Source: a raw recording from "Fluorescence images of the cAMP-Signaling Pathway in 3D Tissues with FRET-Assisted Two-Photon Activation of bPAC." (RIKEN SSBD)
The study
The tool 2pabPAC joins the light-activated adenylyl cyclase bPAC to mTFP1, a two-photon antenna meant to pass energy to bPAC by FRET, so that cAMP production can be aimed at chosen cells. PKA activity is read with the FRET sensor Booster-PKA in MDCK cysts and mouse liver.

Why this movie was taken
It is one of several cyst recordings comparing local with whole-field light; controls lack 2pabPAC or carry its Y72L mutant. This live 3D cyst of MDCK dog kidney cells has sensor and 2pabPAC. Left: sensor brightness (grey). Right: smoothed acceptor/donor ratio (channel identity inferred) over the baseline median, shaded by brightness, from blue (0.80) through cyan, green and yellow to red (1.35 or more); higher means more PKA activity. Imaging is two-photon, 1040 nm, averaging 5 central planes 2 µm apart; 0.166 µm/pixel. Frames are 20 s apart within runs: 5 baseline (0-80 s), 20 after local two-photon stimulation of 3 cells, per file name (154-534 s), 10 after whole-field one-photon light, inferred blue (586-766 s). One black frame marks each pause, when light was presumably given; exact times, doses and target positions are unknown. Motion and bleaching are uncorrected, so the ratio may drift.

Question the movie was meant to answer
Does PKA activity change after each kind of light, and if so where, when and for how long?

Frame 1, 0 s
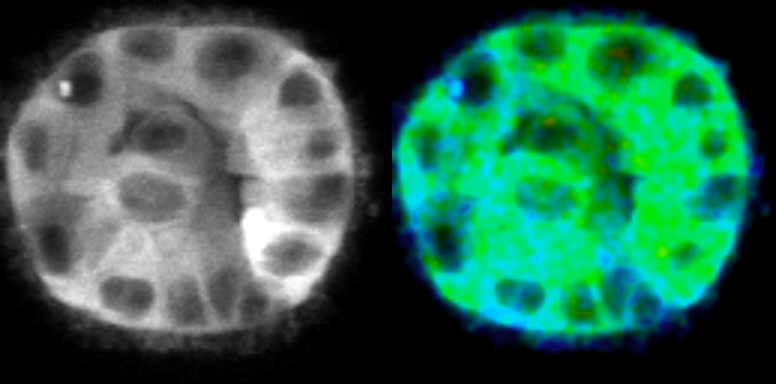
The cyst is resting before stimulation, with PKA activity near its baseline throughout. MDCK cells form a closed epithelium with their bases facing the surrounding matrix and their apical sides facing a lumen. Here the outer cells form a ring, and the dim, curved gap inside is probably the lumen, partly filled by cells lying in or bulging across this section. The sensor fills the cytoplasm and is largely kept out of the nuclei, which appear as dark ovals. One cell beside the gap carries far more sensor than its neighbours, which reflects expression rather than activity, since its ratio is ordinary.

In these cells, cAMP releases PKA's catalytic subunits from its regulatory subunits; phosphorylation of Booster-PKA then raises the FRET ratio, while phosphodiesterases and phosphatases oppose the signal. The experiment will ask whether two-photon light, captured by mTFP1 and passed to bPAC, can make cAMP in three chosen cells, and whether PKA activity stays there or spreads, perhaps through gap junctions. Whole-field light then tests how the rest of the cyst can respond.

The ratio sits around 1 across the cytoplasm, slightly lower toward one side. No cell stands out as active; scattered extremes in dim nuclei and the lumen are probably noise.

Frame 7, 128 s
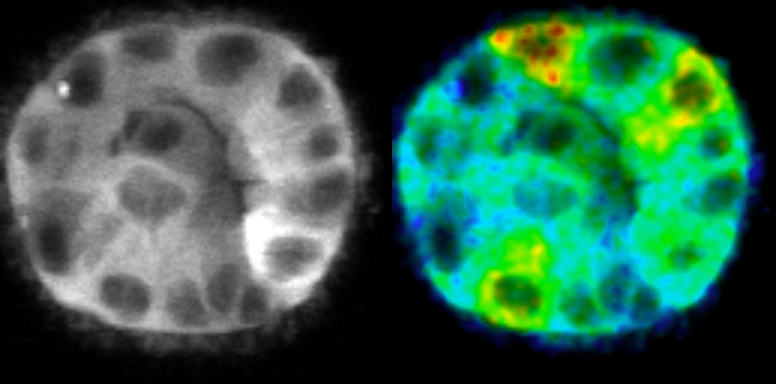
Three separate cells have switched on PKA since the baseline, and the count matches the three cells targeted with two-photon light. The ratio, flat in these cells through all five baseline frames, is high in this first frame after the pause. The likely chain is mTFP1 passing energy to bPAC, cAMP rising, and freed PKA phosphorylating Booster-PKA faster than phosphatases reverse it.

Each response fills the cytoplasm from the outer, basal side toward the apical side and drops sharply at the neighbours. Beyond a thin blurred rim the neighbouring cytoplasm shows no measurable rise, so any cAMP leaking through gap junctions is not yet enough to activate PKA visibly next door. The three cells rise by similar amounts, about 0.14-0.17 above their own baselines. One reaches the highest ratio mainly because it started higher, so its peak does not by itself show more 2pabPAC or more light.

The other cells, including the one richest in sensor, do not rise. Their slight decline began during baseline, so it is probably bleaching drift. The three responders dim by roughly 5% relative to unstimulated cells, as expected if stronger FRET draws energy from the donor, though light-induced donor bleaching would also dim the sensor and mimic a rise; reversal would favour signalling.

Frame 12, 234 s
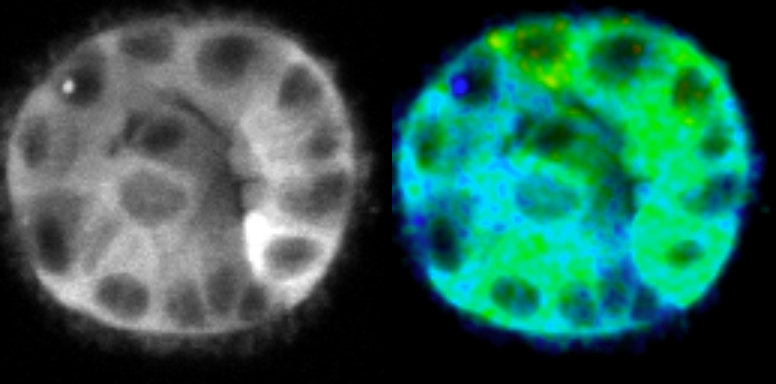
The three stimulated cells are switching PKA signalling back off, and they do so in step. Their excess ratio over unstimulated cells falls steadily over these roughly 100 s, fastest in the first few frames, to about 40% of its starting value in every one. As it falls, the cells also regain sensor brightness relative to the rest of the cyst, so the earlier dimming reverses with the signal. Both reversals favour real signalling over lasting sensor bleaching.

In neurons, the cAMP-gated current evoked by a brief bPAC flash halves in about 10 s [PMC8522238]. If cAMP is cleared similarly fast here, the slower fall seen, halving in a little over a minute, probably reflects PKA subunits reassociating and phosphatases stripping phosphate from Booster-PKA. Because the ratio falls under continued 1040 nm imaging, the imaging light does not sustain the initial response.

One responder still looks highest and the one on the opposite side seems nearly merged with its neighbours, but this mirrors their different resting ratios, not different recovery. No neighbour shows a delayed peak, and the cytoplasm bordering the responders follows the distant cells once its resting level is subtracted, so cAMP spread is not detectable in PKA activity.

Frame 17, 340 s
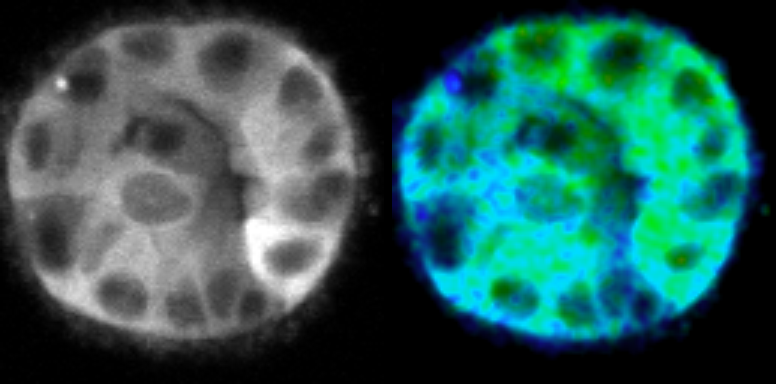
The three stimulated cells have almost finished switching PKA off, and the cyst is settling back toward its resting pattern. By eye one responder still stands slightly above its neighbours while the other two blend in, but all three retain about the same small excess over their own baselines, roughly a fifth of the initial rise. The fall is slower than just after stimulation, as in a simple exponential decay with one half-time of a little over a minute, so no separate late process is needed to explain it. Phosphatases removing the last phosphate from Booster-PKA could set this pace. One local light dose therefore gives a pulse lasting minutes, not a lasting switch.

No neighbour rises as the targets fall, so this interval gives no sign of a delayed cAMP wave through gap junctions. The unstimulated cells also drift slightly lower, probably from bleaching, but the responders fall faster than this shared drift, so most of their decline is recovery. The cells keep their shapes and arrangement, with no visible contraction or swelling accompanying the pulse.

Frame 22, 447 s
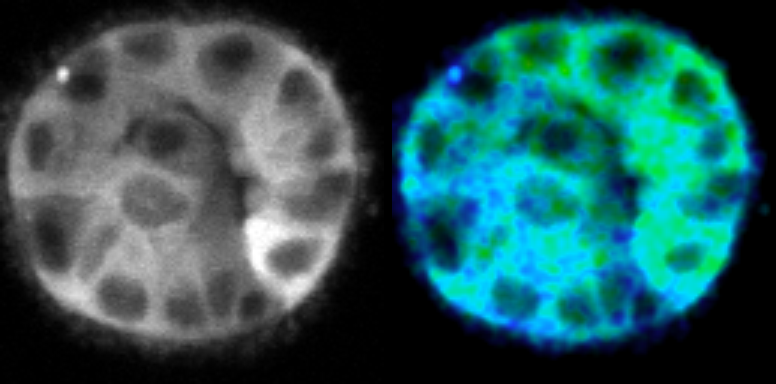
The cyst has returned to a quiet state, with PKA activity in the three stimulated cells no longer clearly distinguishable from their neighbours. One side of the cyst stays mildly higher, including two of the former responders, but it was higher by about the same amount before stimulation, so this is resting unevenness and not a lingering response. Over these 100 s no cell rises again and no neighbour peaks late, so neither rebound cAMP synthesis nor slow spread through gap junctions is visible.

What remains is a slow, shallow fall in ratio, about 5% since the start, across the cyst, including unstimulated cells and the sensor-rich cell. Because it is shared, and cysts lacking 2pabPAC drift down by about 3-4% over a similar run, it is probably mostly uneven bleaching of the FRET pair, although a small drop in resting PKA activity cannot be excluded. Any response to whole-field light should therefore be judged against this lowered level rather than the original baseline. Continued 1040 nm imaging is not visibly driving bPAC, and the cells keep their shape and arrangement.

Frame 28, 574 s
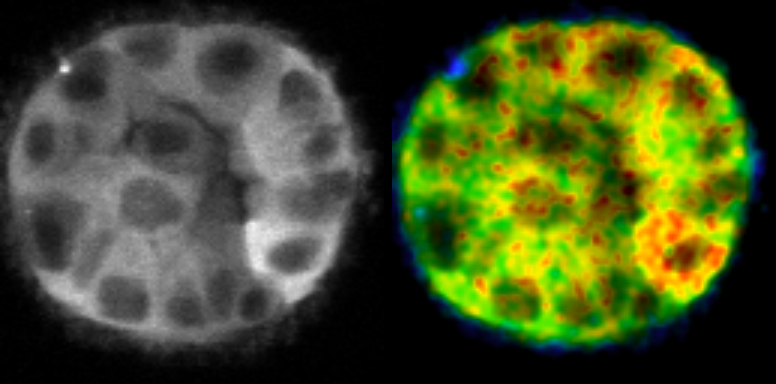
Nearly every cell in the cyst has now switched on PKA together, the result expected if whole-field light drives bPAC directly instead of through the two-photon antenna. The ratio stays low through the rest of the local run, then is about 0.25 higher throughout the cyst in the first frame after the second pause, a larger step than local light gave its targets. Outer and inner cells rise alike, with no front spreading from a source, so cells probably make their own cAMP, although a fast spread during the pause would be missed. The three cells stimulated earlier respond about as much as the rest, so their first pulse left no obvious desensitisation.

The sensor-rich cell, silent after local light, is now among the strongest, rising about 0.28. It could therefore respond all along, so its earlier silence supports spatially confined stimulation. Its modest lead, and the slightly weaker rise on the opposite side, may reflect differences in 2pabPAC level.

Nuclei and lumen also look raised but are dim and noisy. The sensor dims by about 12% across the pause, which donor bleaching or stronger FRET could both produce. Two cysts lacking 2pabPAC neither dim nor rise at this step, so blue light acting on the sensor alone is an unlikely cause; reversal would again favour signalling.

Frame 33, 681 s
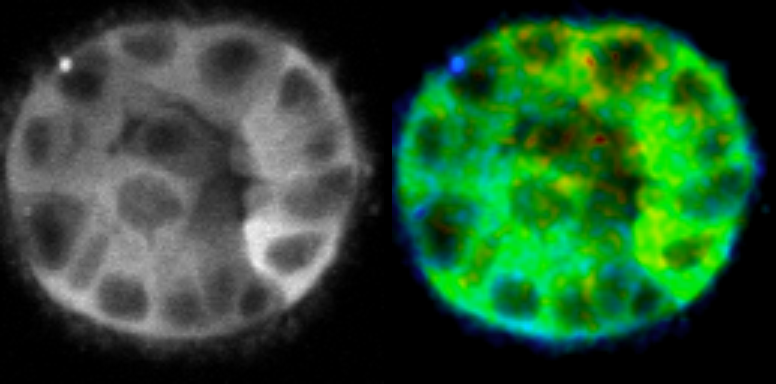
The whole cyst is now switching PKA off, so the response to whole-field light is also a passing pulse. The ratio stays high for about the first 20 s of this run, then falls fastest over roughly the next minute and more slowly afterwards. The cells fall together with no travelling front, as expected if each clears its own cAMP by phosphodiesterase while phosphatases reset Booster-PKA. This reversal argues against donor bleaching as the main cause of the step.

About half of the rise remains across the cyst. The sensor-rich cell keeps a similar fraction, and stays among the highest mainly because it peaked higher and started higher. Cells on the opposite side look closer to rest because their ratio was lower from the start, but they too keep roughly 40-50% of their rise, so recovery runs at nearly the same pace everywhere.

The brief plateau contrasts with the prompt fall after local light, although once the fall begins its half-time, a little over a minute, is much the same. Perhaps the cells made more cAMP, which takes longer to drop below the level that keeps PKA active, but the unknown light timing prevents a firm comparison. The cyst's outline shows no obvious swelling.

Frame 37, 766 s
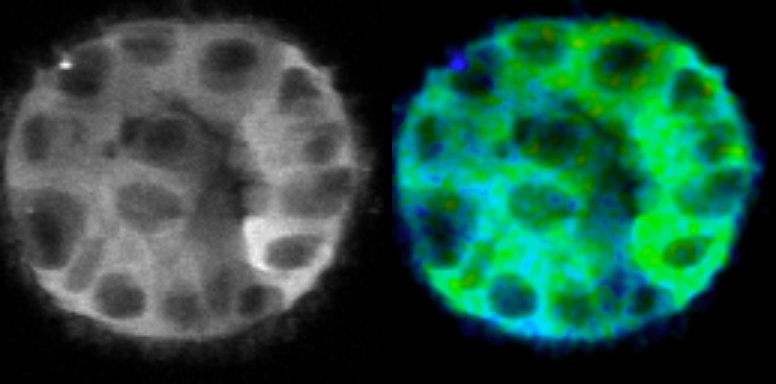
The cyst is still on its way back to rest: PKA activity keeps falling in outer and inner cells together, gradually and without a travelling front, as expected if phosphatases are resetting the remaining Booster-PKA. The raised patches still present at 681 s fade over the next 40-60 s. By 766 s the cytoplasm is back at about its original baseline ratio, but this is not full recovery, because bleaching drift had lowered the resting level before the light. Against that pre-light level, about a fifth of the rise remains, and it is spread across almost the whole cyst.

The sensor-rich cell falls too but stays among the highest, as does its side of the cyst. That pattern is largely the resting unevenness, with at most a slightly larger remainder in this cell.

Both kinds of light thus gave passing pulses lasting minutes, in three cells and then throughout the cyst. Two cysts lacking 2pabPAC show neither pulse, which ties both to the tool. Attributing the local pulse to energy passed on by the mTFP1 antenna still needs the Y72L control, and the cAMP step is inferred, because only PKA activity is read.

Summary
This MDCK cyst has cells that can be driven by light to make cAMP, presumably through 2pabPAC; cAMP frees PKA, which phosphorylates Booster-PKA, while phosphodiesterases and phosphatases reset the system. That chain is known from other work; the movie shows only the PKA readout. From 0 to 80 s PKA activity is near baseline, slightly uneven across the cyst. In the first frames after local two-photon light (from 154 s by the run times; the 128 s label falls in the pause), three separate cells are high by similar amounts, about 0.14-0.17 above their own baselines, while their neighbours are not. They decay in step with half-times of 65-80 s, keep about a fifth of the rise at the 340 s label, and cannot be told from their surroundings at 447 s, while the whole cyst drifts slowly down. After whole-field light (574 s label; run from 586 s), nearly every cell rises together by about 0.25. Activity stays high for about 20 s, falls fastest over the next minute, and by 766 s is back at the original baseline ratio but still about a fifth of the rise above the drifted pre-light level, across almost the whole cyst. The cells keep their arrangement throughout.

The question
PKA activity changes after both kinds of light. Local light gives a pulse in three cells, mostly over in three to four minutes, with no visible delayed spread (128, 234 and 340 s notes; quiet at 447 s). Whole-field light gives a cyst-wide pulse (574 s), about half reversed at 681 s and four-fifths reversed at 766 s; in another 2pabPAC cyst imaged for longer, the ratio went on to reach its pre-light level. The movie answers where and roughly how long clearly, but when only partly: onset and early spread are hidden in the pauses, and drift blurs each endpoint. Two cysts lacking 2pabPAC show no step after either light, only slow drift, so both pulses depend on the tool. The movies do not show that mTFP1 passes the two-photon energy to bPAC, which needs the Y72L control, nor do they measure cAMP.

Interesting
1. The sensor-rich cell ignores local light, yet is among the strongest responders to whole-field light, rising about 0.28 against an average of 0.25, and the three earlier targets respond again about as much as the rest. The small lead may reflect more 2pabPAC or weaker phosphodiesterase activity. I am confident that it responds and that the targets are not desensitised, unsure of the cause of the lead; measure 2pabPAC per cell and repeat with phosphodiesterase inhibition.

2. One outer cell holds a bright, low-ratio spot that shifts about 4 µm from beside its nucleus to the basal edge between 0 and 766 s, mostly in the second half, and stays low when the cytoplasm rises. It could be a lysosome holding sensor with a quenched acceptor, or autofluorescent material. The shift is clear, the identity a guess; test with a lysosome dye and an unlabelled cyst.

3. Local responses stop sharply at cell borders: a few micrometres outside the targets the ratio tracks distant cells to within about 0.01. In MDCK monolayers, PGE2 released by one cell can switch on PKA in about 100 neighbours [PMC10945702], so neighbour activation is possible in this cell line but was not triggered here. Phosphodiesterases may outpace gap-junction leakage, or coupling may be weak. I am fairly sure of the confinement in PKA activity, not of its cause, because sub-threshold cAMP could spread unseen; test with a cAMP sensor, gap-junction blockers and phosphodiesterase inhibitors.

